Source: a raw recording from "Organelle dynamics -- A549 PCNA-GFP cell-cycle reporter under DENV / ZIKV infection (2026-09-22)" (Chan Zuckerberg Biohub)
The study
Live A549 human lung adenocarcinoma cells, endogenously tagged with PCNA-GFP, were left uninfected (well C2) or infected with dengue (C3) or Zika virus (C4) at MOI 5 and imaged in 3D on the mantis label-free and light-sheet microscope. 28 fields were filmed per condition; the collection records organelle and cell-cycle dynamics during infection.

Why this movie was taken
It is one of the dengue fields, not chosen for what it shows, so it may be uneventful. Left panel: PCNA-GFP fluorescence (white), a reporter of DNA replication foci in S phase. Right panel: label-free phase of the same field, one plane. 91 frames, 30 min apart, from 3 h to 48 h after infection; 0.227 µm per pixel; 70,000 cells seeded per well. Virus was added before filming began. No channel shows which cells are infected. Fluorescence is a projection that may not span the cells' whole depth, shown with gamma 0.55 and fixed contrast; the brightest parts can saturate. Bleaching, drift and focus are uncorrected. Fields of one well can overlap, so they are not independent replicates.

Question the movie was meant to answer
In a dengue-exposed culture, how do PCNA signal, cell-cycle behaviour and cell appearance in phase behave over time, and do they differ from the uninfected and Zika wells?

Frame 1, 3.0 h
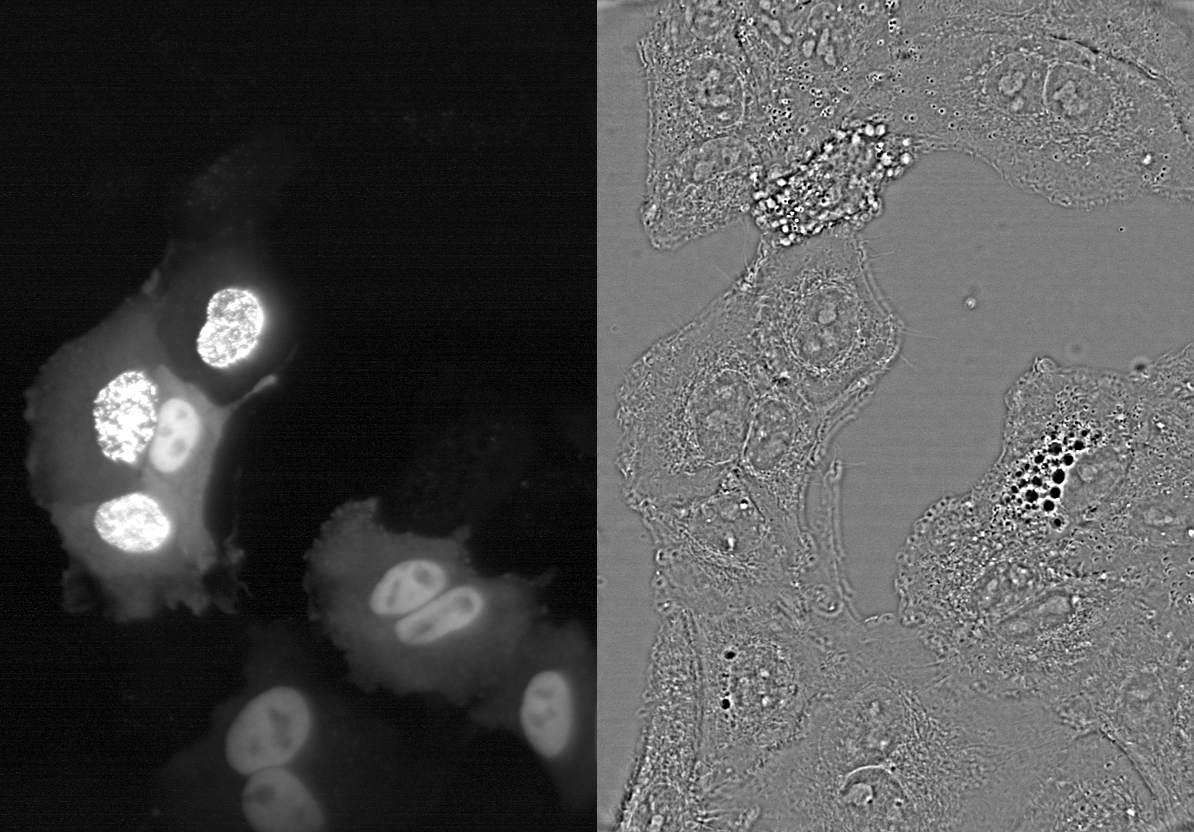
These A549 lung carcinoma cells are cycling out of step with one another, and tagged PCNA reports where each cell stands. PCNA is the sliding clamp that holds DNA polymerases on the template. During S phase it gathers at active replication sites, while in G1 and G2 it spreads through the nucleoplasm and is largely excluded from nucleoli. Three neighbouring nuclei are replicating DNA, with dense foci throughout; saturation makes their exact S-phase stage uncertain. The nucleus wedged among them, and those in the cells below, have smooth PCNA with dark nucleoli, so they are outside S phase, though G1 and G2 cannot be separated here. Several cells visible in phase, especially at the top, show almost no PCNA-GFP, probably because tag expression varies or they lie outside the projected depth.

The cells are mostly flat and spread, with intact nuclei and ruffled free edges. One cell is packed with dark round inclusions, possibly lipid droplets, and a compact, highly granular body at the upper junction may be a dying cell. Dengue copies its RNA on ER membranes, and at 3 h it would typically be entering or starting translation, so these features probably predate any viral effect. The movie tests whether replication, division and survival later change, but not which cells are infected.

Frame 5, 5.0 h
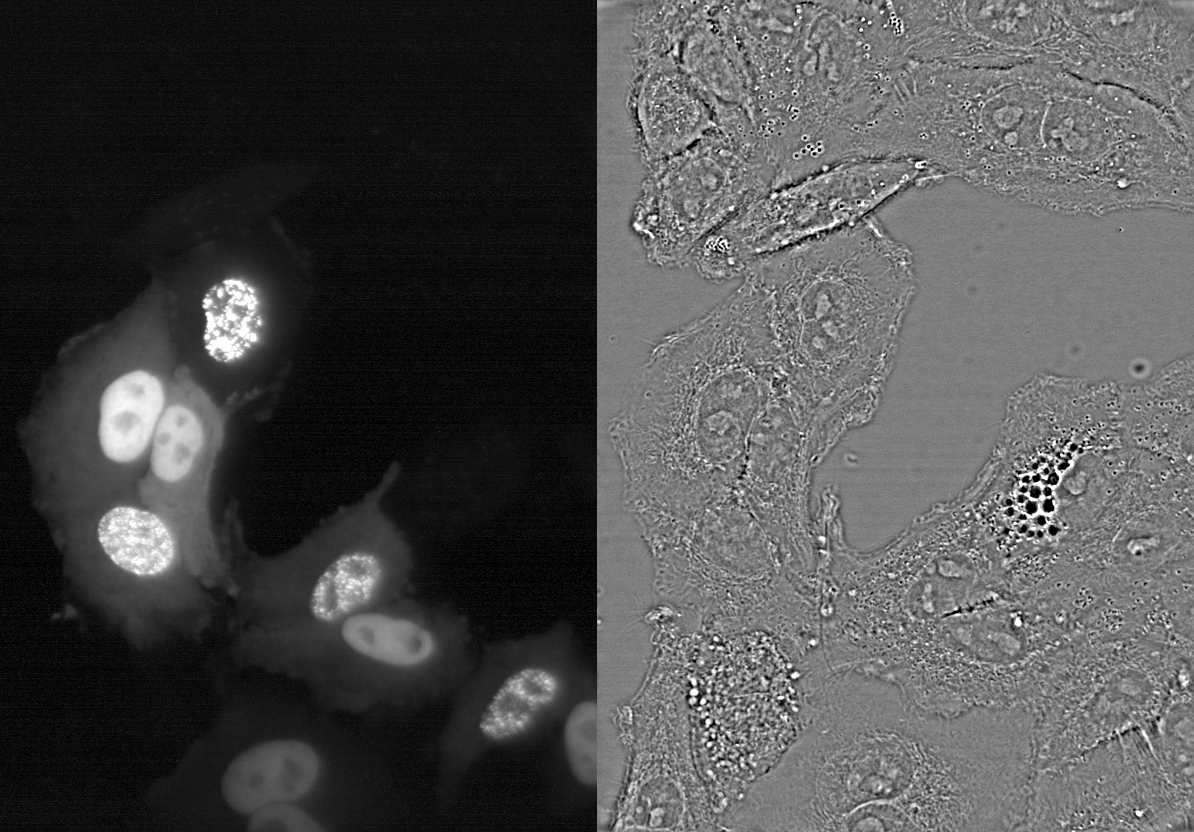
Replication continues in these dengue-exposed cells, and two boundaries of S phase are now visible. In one of the three replicating nuclei, PCNA condenses into a few large foci by 4 h, then turns almost smooth by 4.5 h. That nucleus was finishing its late-replicating DNA and has entered G2, as clamps unload and PCNA returns to the nucleoplasm. The nucleus above it also shows sparser, coarser foci, probably moving toward late S, while the third still has many fine foci.

Conversely, one nucleus of the close pair gains foci at 4.5 h and the nucleus nearer the field edge clearly does by 5 h, so both were in G1 and have fired origins. The other member of the pair stays smooth; nuclei sharing cytoplasm usually start S together, so these are probably separate cells.

In phase, a flat cell rounds within 30 min, anchored by retraction fibres, then becomes granular: probably mitosis, though death is possible. The earlier granular "dying" body has respread into an elongated cell, so it was more likely a rounded, blebbing live cell.

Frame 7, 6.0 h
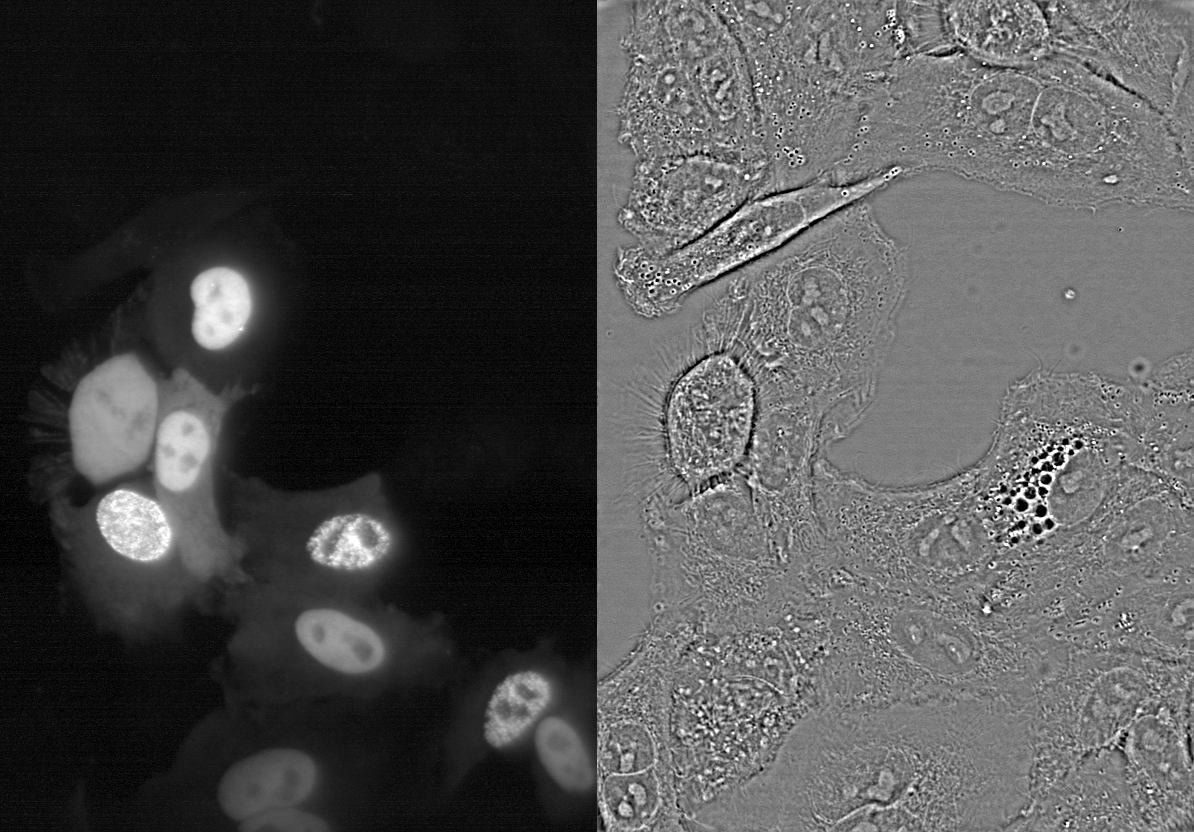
The first cell to finish S phase has now entered mitosis. Its PCNA was still confined to a smooth nucleus at 5.5 h, but by 6 h it fills the whole rounded cell, because the nuclear envelope has broken down. The irregular darker patches inside are probably condensed chromosomes that exclude PCNA, and retraction fibres still tie the cell to its former footprint. If its S phase ended near 4.5 h, G2 lasted only about 1 to 1.5 h, short for human cells.

The nucleus above it completes replication: a few large foci at 5.5 h become smooth PCNA by 6 h, with only a couple of specks left, so it is entering G2. Three other nuclei continue replicating. The close pair of nuclei move apart, supporting separate cells.

A flat cell at the top edge, almost without PCNA-GFP, also rounds, probably into mitosis. The granular cell below flattens, which makes death less likely, but daughters are not clearly resolved. Nothing yet suggests a cell-cycle block.

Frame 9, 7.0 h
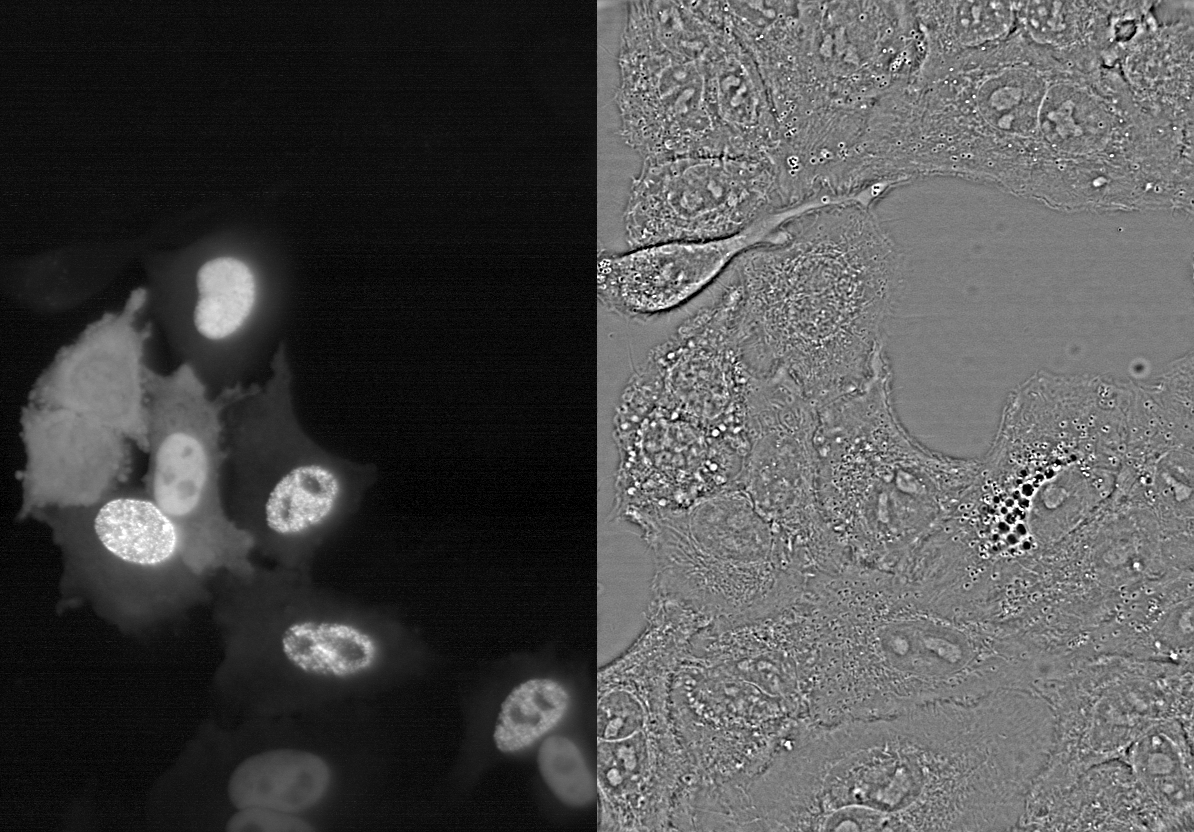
The mitotic cell has completed a normal-looking division. By 6.5 h it is two rounded, blebbing daughters, each with a dark band where condensed chromosomes exclude PCNA, so anaphase came within about an hour of envelope breakdown. By 7 h both daughters are respreading. PCNA still fills their cytoplasm and the nuclei are barely distinct, probably because the new envelopes have only begun to reimport it.

The second cell to leave S phase may already be in prophase: its PCNA stays inside the nucleus, but the dark nucleoli have faded, and phase shows mottled texture in their place. Nucleolar breakdown as chromosomes condense would explain this, though a focus change could too.

The lower nucleus of the close pair becomes faintly textured at 6.5 h and has clear foci by 7 h, so it enters S about two hours after its neighbour. Its neighbour keeps replicating while its cell edge advances into the gap. Exit from G1, replication and division therefore all still proceed in this dengue-exposed field.

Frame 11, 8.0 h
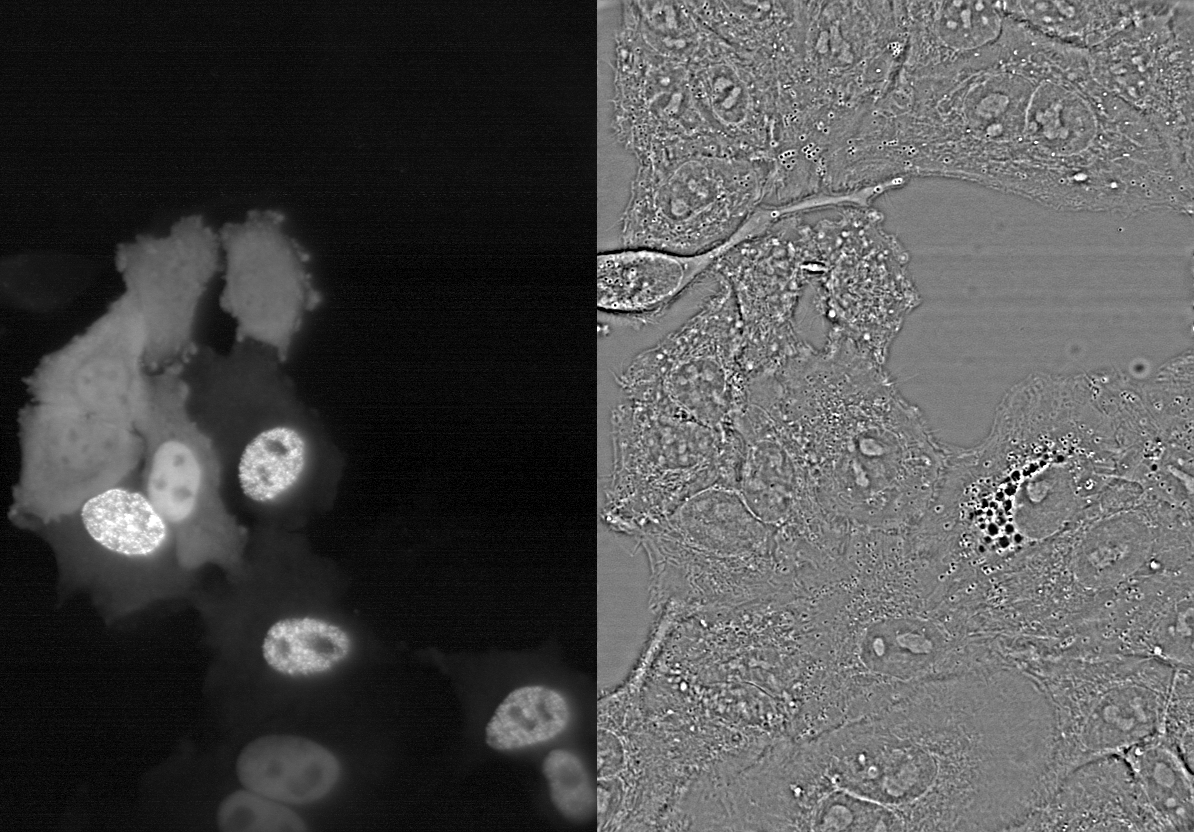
The second cell to leave S phase has also divided, confirming the earlier prophase reading. Its PCNA was still nuclear at 7 h. By 7.5 h it fills a dumbbell-shaped cell with a cleavage furrow, and dark bands in each half mark separated chromosomes that exclude it. Envelope breakdown, chromosome separation and furrowing therefore all fell within about 30 min. By 8 h the daughters respread, with an open gap between their bodies and a small bright structure in phase between them, possibly the midbody. This cell's G2 was also only about 1 to 1.5 h.

The first daughters have flattened, and their nuclei and small nucleoli are faintly distinguishable, yet cytoplasmic PCNA remains nearly as strong as nuclear. Nuclear recovery is thus slow compared with respreading. The wedged nucleus's cell also has high cytoplasmic PCNA, so it is probably in G1, further past its own division.

The replicating nuclei keep their foci, still without sign of a viral block.

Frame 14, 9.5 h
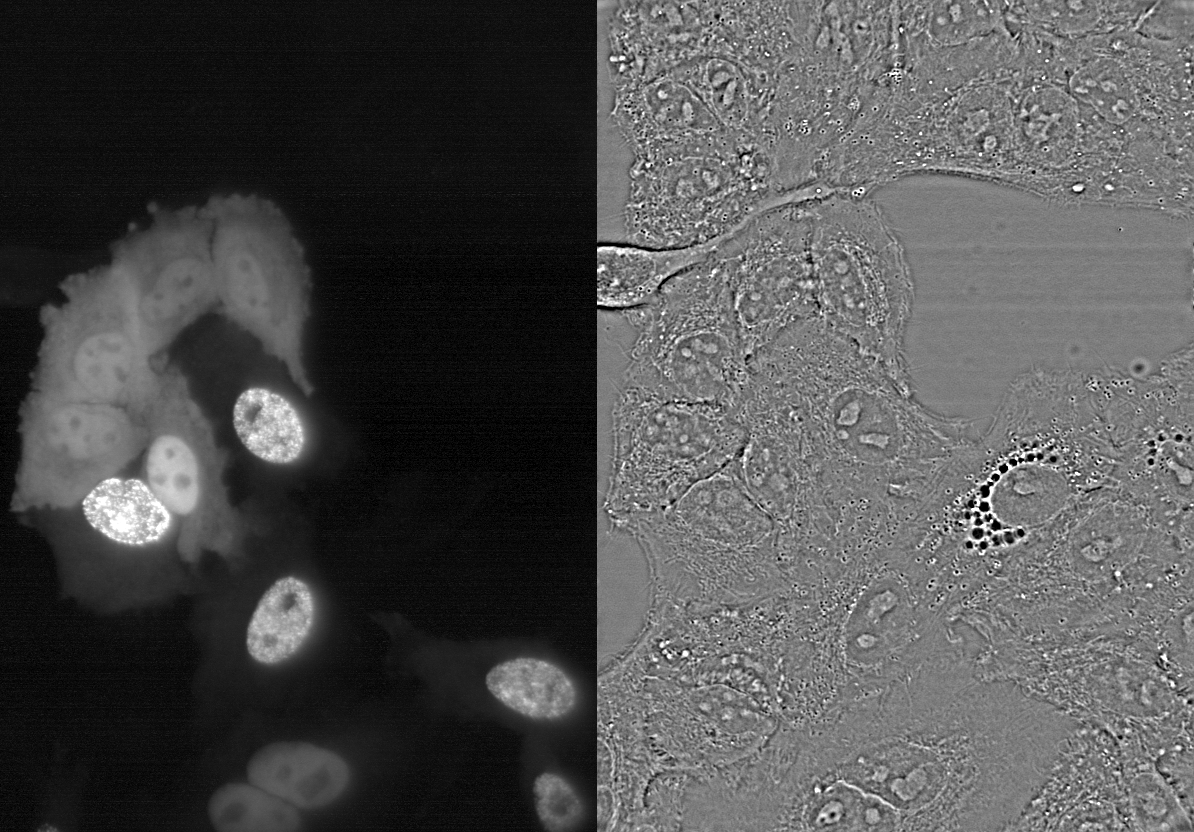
The daughters of both divisions are rebuilding interphase nuclei and settling into early G1. At 8 h the second pair had almost uniform PCNA. By 9 h their nuclei stand out with small dark nucleoli, and by 9.5 h they are clearer still, as are those of the first pair, where phase now shows rounded nuclei with nucleoli. PCNA is therefore probably being reimported, although thinning of the spreading cytoplasm would also raise the contrast. The second daughters close the gap between them by about 9 h, and one extends a tapering tail along the neighbouring replicating cell. The wedged nucleus looks like a later G1 version of these cells: smooth and bright, with PCNA still high in its cytoplasm.

The brightest nucleus has now replicated for at least 6.5 h, and its foci look coarser, perhaps moving past early S. Next to the corner nucleus, which has been replicating since 5 h, a second nucleus at the very edge of the field becomes textured at 8 h and has distinct foci by 8.5 h, so yet another cell leaves G1. The dim pair below stays smooth. Nothing suggests stalled cycling.

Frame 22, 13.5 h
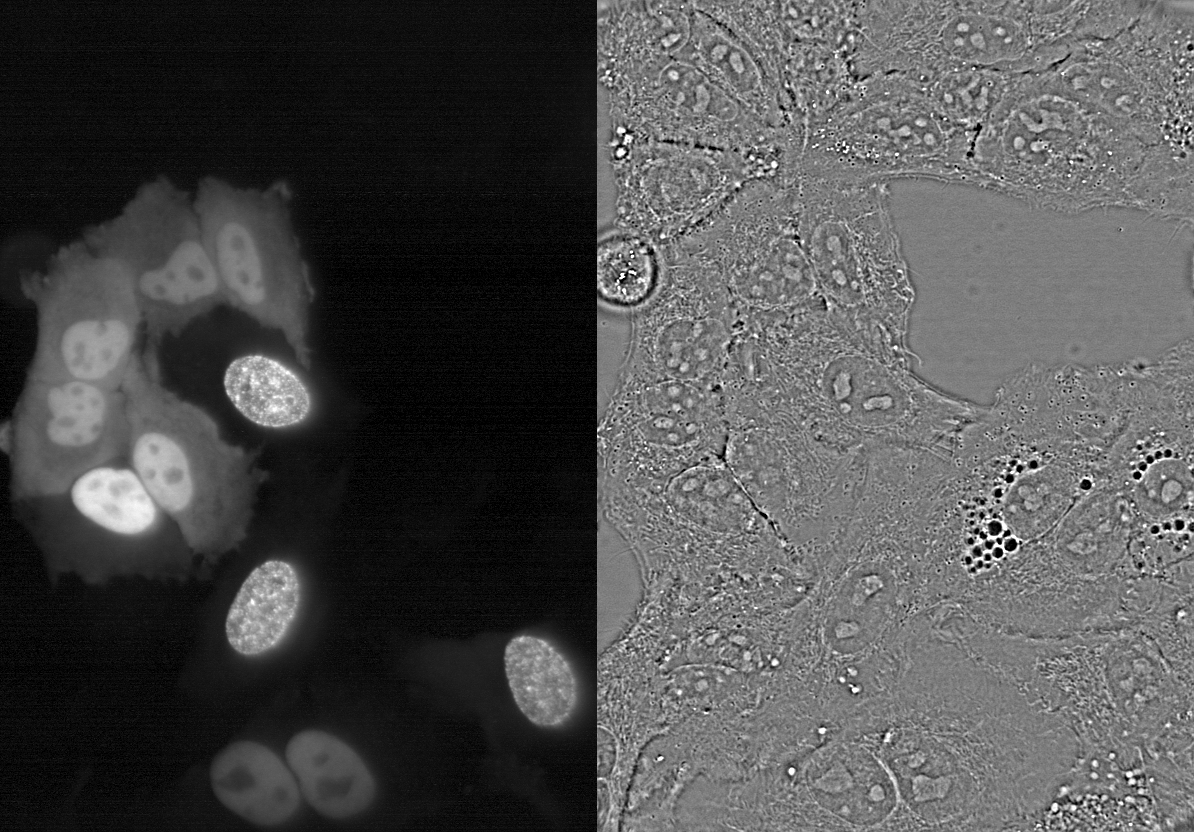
The brightest nucleus has finished replicating its DNA and entered G2. Its PCNA foci become fewer and larger through 11.5–12 h, a late-S pattern, then give way to smooth PCNA with dark nucleoli by 13 h as clamps unload. It was already replicating at 3 h, so its S phase lasted at least 9 h. Of the four nuclei that fired origins during filming, one has left the field and three still have foci; the one that began near 4.5 h now shows them at the nuclear rim too, suggesting mid S.

The four daughters remain in G1, without foci, about 6–7 h after division. Their nuclear PCNA now clearly exceeds the cytoplasmic signal, supporting gradual reimport. Some of these nuclei are lobed, a shape change of unknown cause.

Weakly labelled cells divide too. In phase, a large flat cell above the gap rounds on retraction fibres at 10.5 h and has respread by 11 h, and another near the top does the same at 12.5–13 h, both probably mitoses. The elongated cell at the left edge has retracted its process and rounded by 10.5 h, and stays round and granular through 13.5 h. That outlasts the mitoses seen so far, so mitotic delay, detachment or early death are all possible; infection cannot be assigned.

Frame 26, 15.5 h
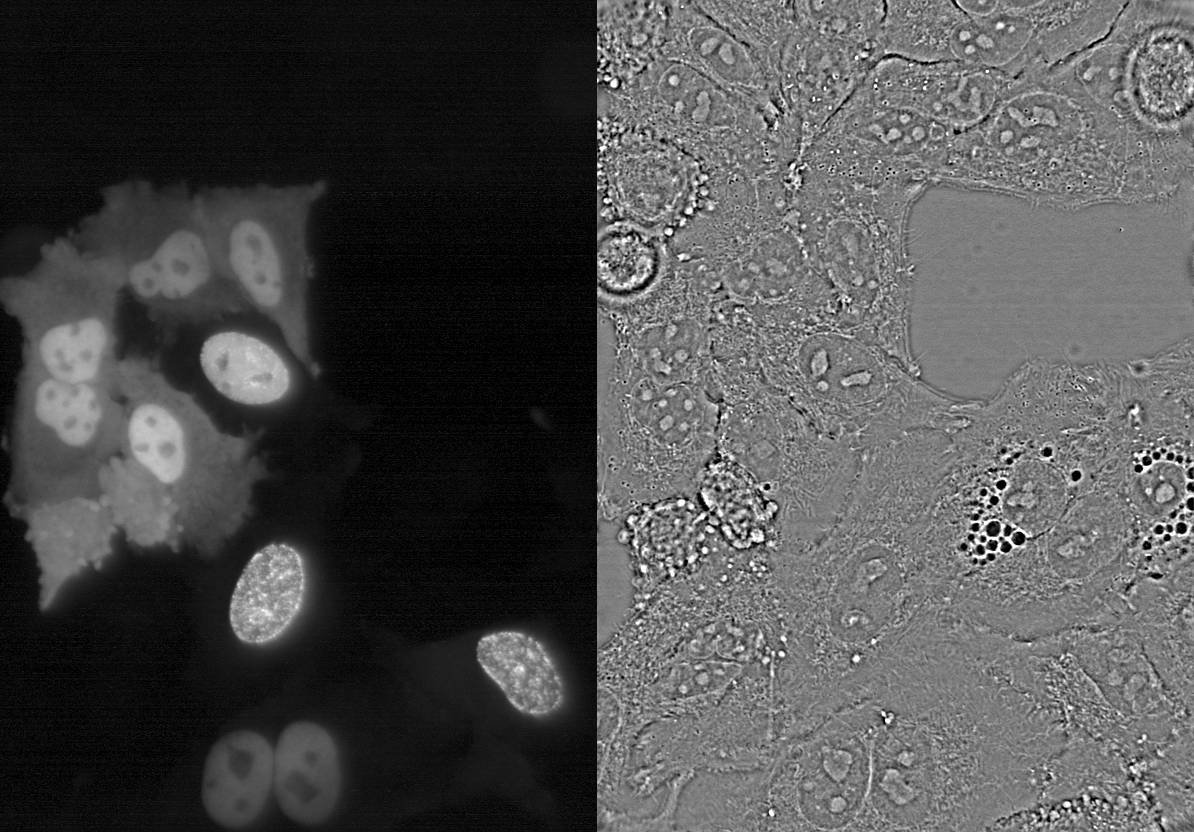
The cell that finished S phase near 13 h has divided on the same schedule as the two before it. Its PCNA is nuclear at 14 h, fills a round cell tied by retraction fibres at 14.5 h, and by 15 h is shared between two blebbing daughters, which are respreading by 15.5 h. Its G2 was again about 1 to 1.5 h, so a short G2 may be typical here.

The oval nucleus that fired origins near 4.5 h loses its foci abruptly. They are dense and mid-S-like at 15 h; by 15.5 h the PCNA texture has fallen by more than half, leaving weak specks on an almost smooth background. It skipped the sparse, coarse late-S stage that preceded every earlier exit here and that normally marks the end of S phase (PMC5464964). Clamps may therefore have unloaded before replication was complete, although a very brief late S cannot be excluded. The corner nucleus, replicating since 5 h, and the central one, since 7 h, keep their foci. The four older daughters remain in G1, and the dim pair has stayed out of S for over 12 h.

In phase, an upper-left cell contracts and blebs from 14.5 h with its nucleus apparently still outlined, suggesting stress or early death rather than mitosis. The cell below it has stayed round about 5 h, making normal mitosis unlikely. Another rounds at the upper right, probably to divide.

